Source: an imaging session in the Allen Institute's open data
# Cells in the middle layers of mouse visual cortex track where the eye is pointing

For five minutes of this session a mouse faced a blank grey screen, and its primary visual cortex had almost nothing to report. Yet when the eye jumped to the right and stayed there, one group of excitatory neurons became active and remained so. When the eye jumped left, another group took over. Together the neurons gave the angle of the eye with a typical error of about 1.5°.

This mouse moved its eyes often, and that shaped much of what its cortex did. Gaze influenced which cells were active on a blank screen, which spot each cell saw, and how alike two showings of a film looked to the circuit.

## The circuit and the experiment

Primary visual cortex (V1) receives the retinal image through the thalamus. Much of that input lands in layer 4, a dense sheet of small neurons. Below it lie the larger pyramidal cells of layer 5, which send output to the midbrain and other distant targets. Each neuron sees a small region, its receptive field, that is fixed to the retina. To know where something lies relative to the head, the brain must combine this picture with the position of the eye.

The recording comes from the Allen Institute's V1 Deep Dive project. A six-month-old female mouse, whose excitatory neurons made the calcium indicator GCaMP6s, watched a screen for an hour with her head fixed. She was free to run and had no task. Six planes, 338 to 418 µm deep, were each imaged six times a second. Many neurons showed up in several planes, and the 1,714 outlines amount to about 1,112 cells. "Firing" below is inferred from their calcium signals.

The stimuli were conventional: drifting gratings, either full-screen or in a 30° patch, flashed light and dark spots, photographs, and a 30-second film shown 30 times. The film reliably drove 86% of cells, flashed spots revealed receptive fields in 34%, and 29% distinguished among the full-screen gratings.

The mouse ran 18% of the time, with her pupil a third wider than at rest. She made 466 clear saccades, the quick jumps of the eye, at 6 a minute when still and 18 a minute when running. They were mainly horizontal and typically 5.6° long, and gaze stayed within a 15° span for nine-tenths of the time. Angles are approximate, because they are calibrated from the shift of the receptive fields. Left and right refer to the screen.

## 1. Up to one cell in six follows eye position on a blank screen

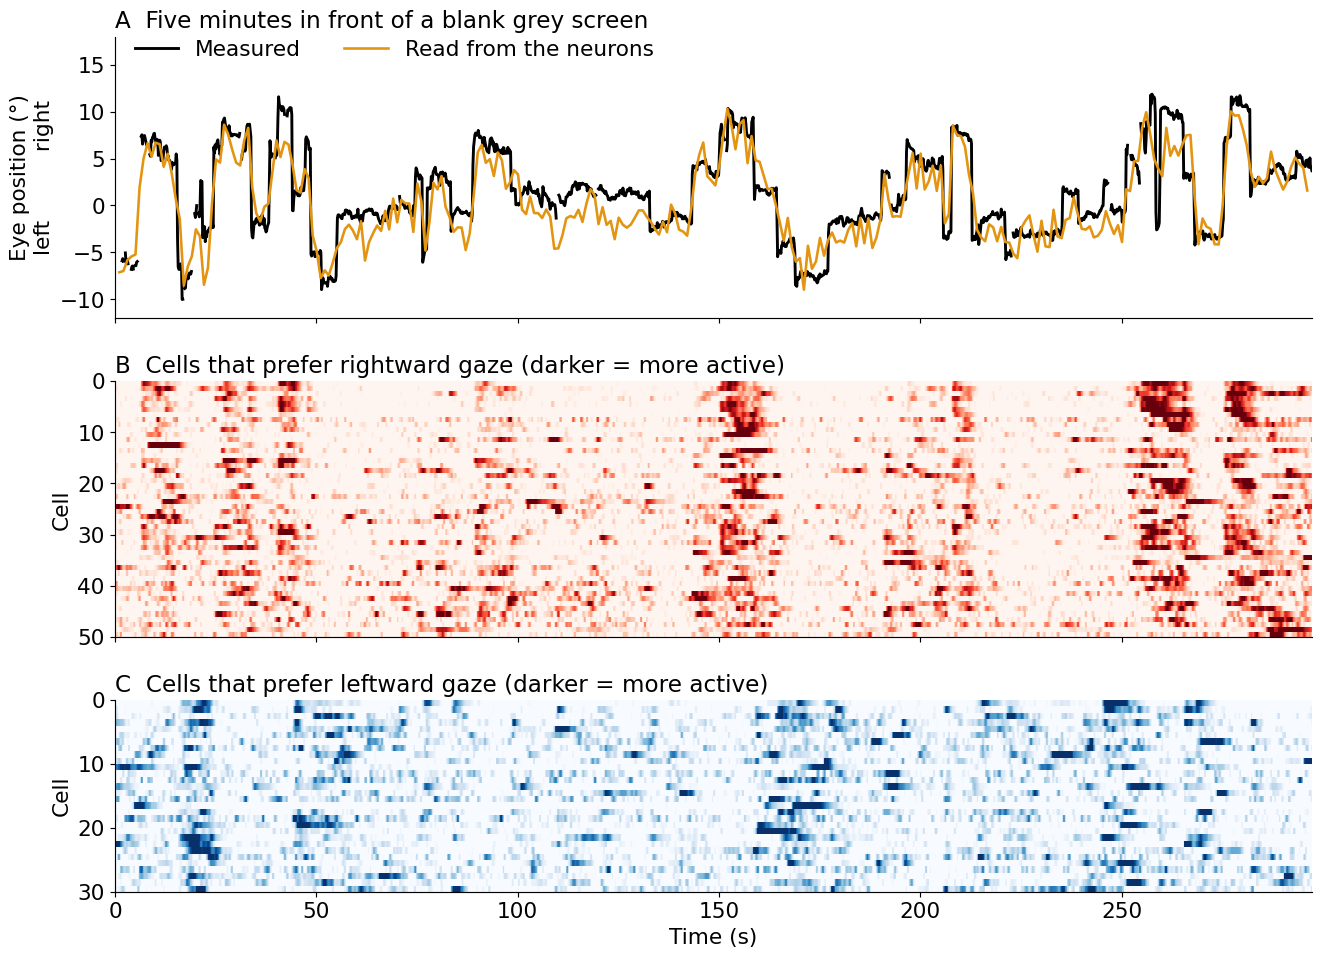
*Eye position and neural activity during the grey period. The readout in A and the cells in B and C were chosen using other parts of the session.*

On the grey screen, 189 cells (17%) followed horizontal eye position after allowing for running, pupil size, eyelid opening and slow drift. With the eye record shifted in time, about two cells did so, and never more than 14. Of the 189, 144 preferred rightward gaze and 45 leftward. The two kinds were intermingled, and such cells occurred in every plane. The population as a whole fired about equally with the eye on either side, so gaze mainly changed which cells were active.

In a typical position cell, gaze explained less than a tenth of the fluctuation in activity, but together the cells were precise. A readout of the population, fitted only while stimuli were playing, tracked the eye through the grey period with a correlation of 0.90. Its median error was 1.5°, against 3.0° for always guessing the average position. Running, pupil size and eyelid opening together predicted nothing of gaze in that period.

The effect held when the mouse was still (170 cells) and when the two seconds after each saccade were ignored (196 cells). A shift of focus is an unlikely cause. It should brighten a cell in one plane and dim it in another, but outlines directly above and below these cells changed in the same direction in 120 of 134 cases.

The exact count is less secure, ranging from about 120 to 200 with how the link to gaze is measured. The surrounding mesh of axons and dendrites also brightened with rightward gaze. Discounting it more strictly left 145 cells, 89 preferring right and 56 left, so part of the rightward majority may be borrowed from the background. A measure that keeps only sharp calcium transients found 47 cells, still far above chance.

## 2. The position signal lasts, and it survives a change of scene

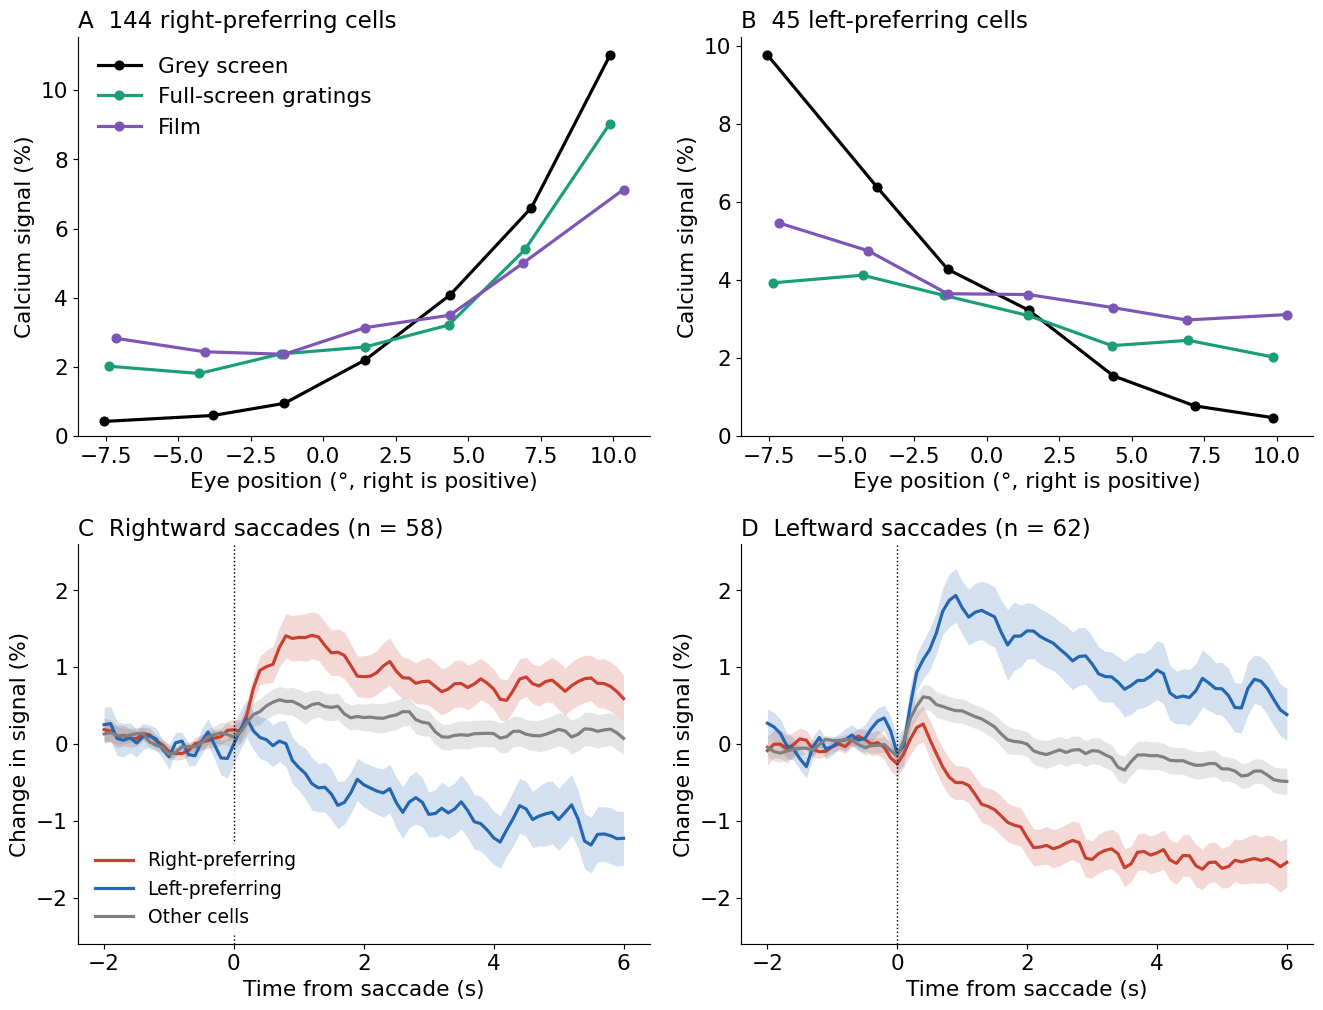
*A, B: activity against eye position. The cells were picked on the grey screen, so the coloured curves are independent tests. C, D: the same cells around saccades made outside the grey period; shading is the standard error.*

Right-preferring cells were quiet over the left half of the eye's range and climbed ever more steeply to the right of centre. During the grating blocks, 116 of the 144 were most active at the rightmost positions. Left-preferring cells sloped the other way, about as steeply on the grey screen but more gently during stimuli. The code resembles two opposed ramps, with few cells peaking at intermediate angles.

About 90% of the 189 cells leaned the same way during full-screen gratings and during the film, with roughly half the slope they had on grey. Right-preferring cells fired 2.3 times as much with the eye well to the right as with it to the left during gratings, and 1.7 times as much during the film. For cells with no preference on grey, the ratios were 1.3 and 1.2. Rapidly flashed stimuli weakened the signal further: only 76% of cells kept their side during spots and 72% during photographs.

The signal also outlasted the movement. More than ten seconds after the last saccade, the dependence on position kept 60–70% of its early strength. That is too long for the fading of the indicator to explain.

In monkeys, gaze direction is known to scale the responses of V1 neurons (Trotter and Celebrini, 1999). One candidate source here is an input from outside the retina, either a copy of the command that holds the eye in place or feedback from the eye muscles. Such an input could produce ramps that begin at a threshold and survive a change of scene. Posture is another candidate, because head-fixed mice try to turn their heads when they make saccades (Meyer and colleagues, 2020). These cells could be reporting that effort.

A visual explanation remains open. The screen's edges and surroundings were there in every scene, and the receptive fields crowded towards one of its long sides, over a third of them in the outermost row of spots. Cells with fields far from that side followed gaze almost as often as cells with fields near it (17% against 21%), which argues against a simple edge response. However, preferred side was weakly related to field location (correlations below 0.2). And the gaze signal in the surrounding mesh was strongest in tissue that looked towards the edge, and nearly absent in tissue that looked farthest from it. Only a recording in darkness could settle the matter, and this session has none with usable eye tracking.

## 3. Saccades bring a burst, with little warning beforehand

Most saccades were also followed by a brief, shared burst, whichever way the eye went. Population firing in the following half second was on average 64% higher than shortly before. The rise was 79% in a stationary mouse and 91% for the 45 saccades on the grey screen, so it needed neither running nor a pattern on the screen. The surrounding mesh brightened too, but the cell bodies took part: their large calcium transients became 50–65% more frequent. After the burst the two position groups parted, and they stayed apart for seconds.

At first sight the circuit seems to know the next saccade in advance. Activity half a second before a jump predicted its direction in 68% of 348 cases. But the eye tends to jump back towards the centre, and its starting position alone predicted 69%. The change in activity leading up to the jump predicted only 53%, close to a coin toss, whereas the change across the jump gave 76%. The apparent forecast is most simply explained as a report of where the eye already is.

Running was similar. Before 14 starts from at least eight seconds of rest, neither mean activity nor the pupil rose in advance; if anything, firing dipped. Activity rose within the first second of movement, and the pupil was about 16% wider one to three seconds in.

Electrical recordings have shown that the pulvinar, a higher-order nucleus of the thalamus, sends mouse V1 a direction-specific saccade signal that persists when the retina is silenced (Miura and Scanziani, 2022). Its signal begins a fraction of a second before the eye moves, a lead too short for this imaging to resolve. That pathway may contribute to the burst here. So may a brief arousal, since the pupil and eyelids widened by 4–5% after saccades even in the stationary mouse.

## 4. Receptive fields travel with the eye

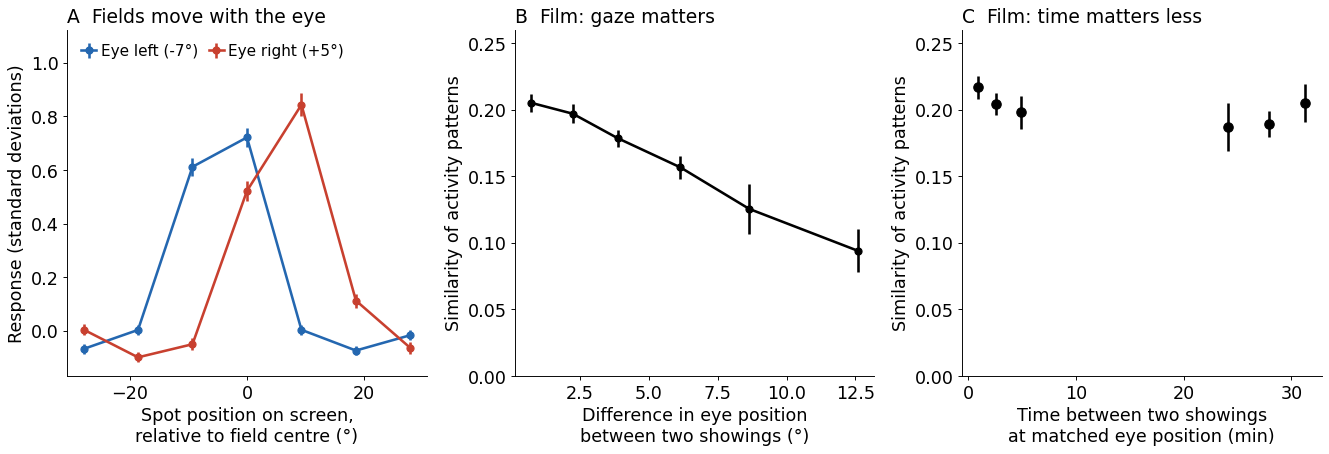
*A: average receptive-field profile of 284 cells at two eye positions. B, C: correlation between the population's responses to the same second of film on two showings, with the mouse still. Bars are standard errors.*

A circuit that has eye position available could in principle use it to hold its picture of the world steady. These cells' receptive fields nevertheless slid across the screen with gaze, by a little more than one stimulus square, some 12°, between leftward and rightward positions. Allowing for the slide improved the prediction of responses to held-out spots in 82% of 284 mapped cells, raising the mean correlation from 0.13 to 0.17. Eye positions taken from the wrong time made the prediction worse. Because the eye's angle is calibrated from this slide, a partial compensation for gaze would go unnoticed.

The grating patch provided an accidental second test. It missed most of the receptive fields, whose centres typically lay about 35° from its middle. Only 5% of cells distinguished among the patch gratings, against 29% for full-screen ones. Leftward gaze carried the fields towards the patch, and the 56 patch-tuned cells then responded nearly three times as strongly as with rightward gaze, a signal change of 2.0% against 0.7%. Their responses to full-screen gratings showed no such trend.

This is the behaviour expected of cells wired to fixed places on the retina. The population thus holds a retinal picture and an eye-position signal side by side, and often in the same cells: 87% of the position cells also followed the film, the same share as among cells in general. A downstream area could combine the two to locate objects relative to the head. Whether any does so is a guess.

## 5. A shift of gaze alters the film response more than half an hour does

Two showings of the same second of film evoked patterns that correlated at 0.21 when the mouse was still and the eye was in nearly the same place. With the eye more than 10° apart, the correlation fell to 0.09. Leaving out the 189 position cells hardly changed this (0.20 to 0.10). Most of the loss therefore probably comes from different parts of the picture falling on the receptive fields.

Time did much less. At matched gaze, showings a few minutes apart correlated at 0.21, and showings about 27 minutes apart at 0.19. Gaze uniquely accounted for 18% of the variation in similarity between showings, running and pupil size for 12%, and elapsed time for about 0.1%. The circuit was not wholly unchanged, since firing in the still mouse was 24% higher in the later film block. But the pattern of which cells answered which scene largely held.

Slow change in cortical responses, called representational drift, is known to be partly explained by changes in behavioural state (Sadeh and Clopath, 2022). In this mouse, over this short span, the direction of gaze mattered at least as much as arousal. The result says nothing about drift over days.

## 6. During the film, running lifts the large cells two to three times as much as the small ones

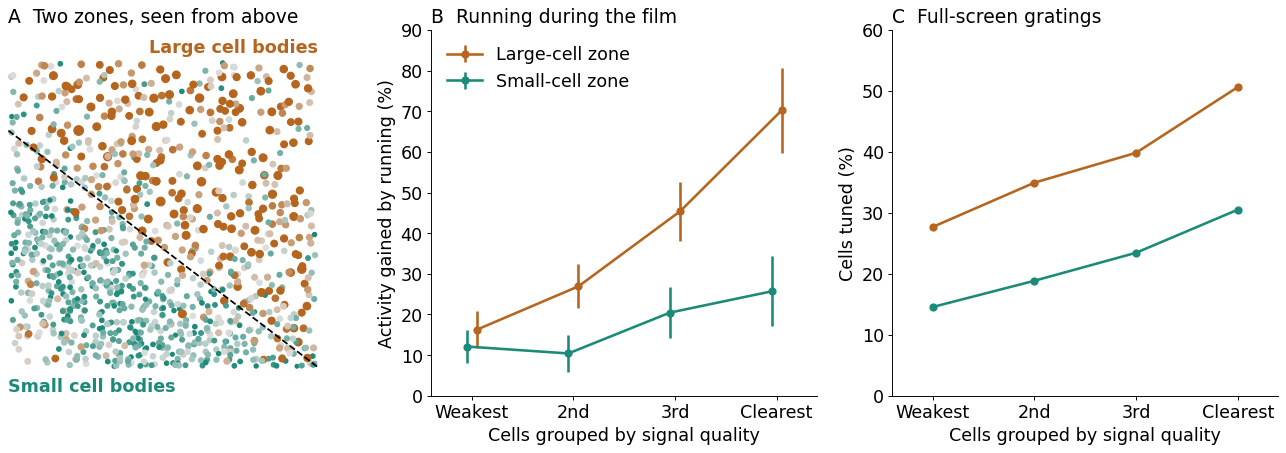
*A: all cells, coloured by the size of the cell body. B, C: the two zones compared at matched signal quality. Bars are standard errors across film showings.*

The imaged tissue was not uniform. One side held 651 small, tightly packed cells. The other held 461 cells about 45% larger in cross-section and detected at less than half the density. The small-cell zone shrank slightly with depth. The planes probably cut obliquely through the border between layer 4 and upper layer 5, although no anatomical marker confirms this.

For the same moments of film, running raised firing by about 50% in the large-cell zone and by about 20% in the small-cell zone, each uncertain by 10 to 15 percentage points. The gap appeared in both film blocks and survived allowing for gaze. Large cells gave cleaner signals, but that does not explain it: among the clearest quarter of cells the gains were 70% and 26%, although the zones barely differed in the weakest quarter. The gap also depended on the scene. During photographs the gains were about 75% and 45%. On the grey screen, running raised both zones by about 35%, though that rests on only 15 seconds of running.

The large-cell zone also had twice the share of grating-tuned cells, 41% against 21%. This difference is harder to assign to layer, because the small cells' fields lay about 12° nearer the screen's edge. Among cells with fields at similar intermediate heights the gap narrowed to 32% against 22%, whereas the difference in the effect of running remained.

Position cells were about equally common in the two zones, at 16% of the large-cell zone and 18% of the small-cell zone. The mesh around them differed more. On the grey screen its gaze signal was three times as strong in the small-cell zone, which could reflect either the layer or its view of the screen's edge.

Running is known to amplify visual responses in V1, in part through acetylcholine and the release of pyramidal cells from inhibition. A plausible guess is that large pyramidal cells, with dendrites reaching the cortical surface, collect more of this modulation.

## 7. Gaze, arousal and the scene are each spread over many cells

On the grey screen, 30 randomly chosen cells tracked the eye with a correlation of about 0.55, and 100 cells reached 0.75. Across the whole session, where visual responses compete with the position signal, 100 cells reached 0.55 and the full population 0.76. Arousal was about as accessible: the same numbers of cells tracked pupil size at 0.57 and 0.82. One hundred cells ranked a running second above a non-running one 85% of the time, and all cells did so 97% of the time.

Information about the stimulus also built up gradually. Thirty cells identified which of the film's 30 seconds was playing on 39% of held-out occasions, 100 cells on 66%, and all cells on 89%. For the 12 directions of a full-screen grating, where chance is 8%, 100 cells gave 38%, 300 gave 55% and all gave 71%. The slow climb is what one expects if each cell answers only a few stimuli, and does so unreliably.

Numbers also buy some tolerance to eye movements. With gaze more than 5° from its usual position, the whole population still identified the second of film 81% of the time, compared with 93% at central gaze. Eye movements rearranged the response considerably, yet enough of it remained to recognise the scene, while the same population reported where the eye had gone.

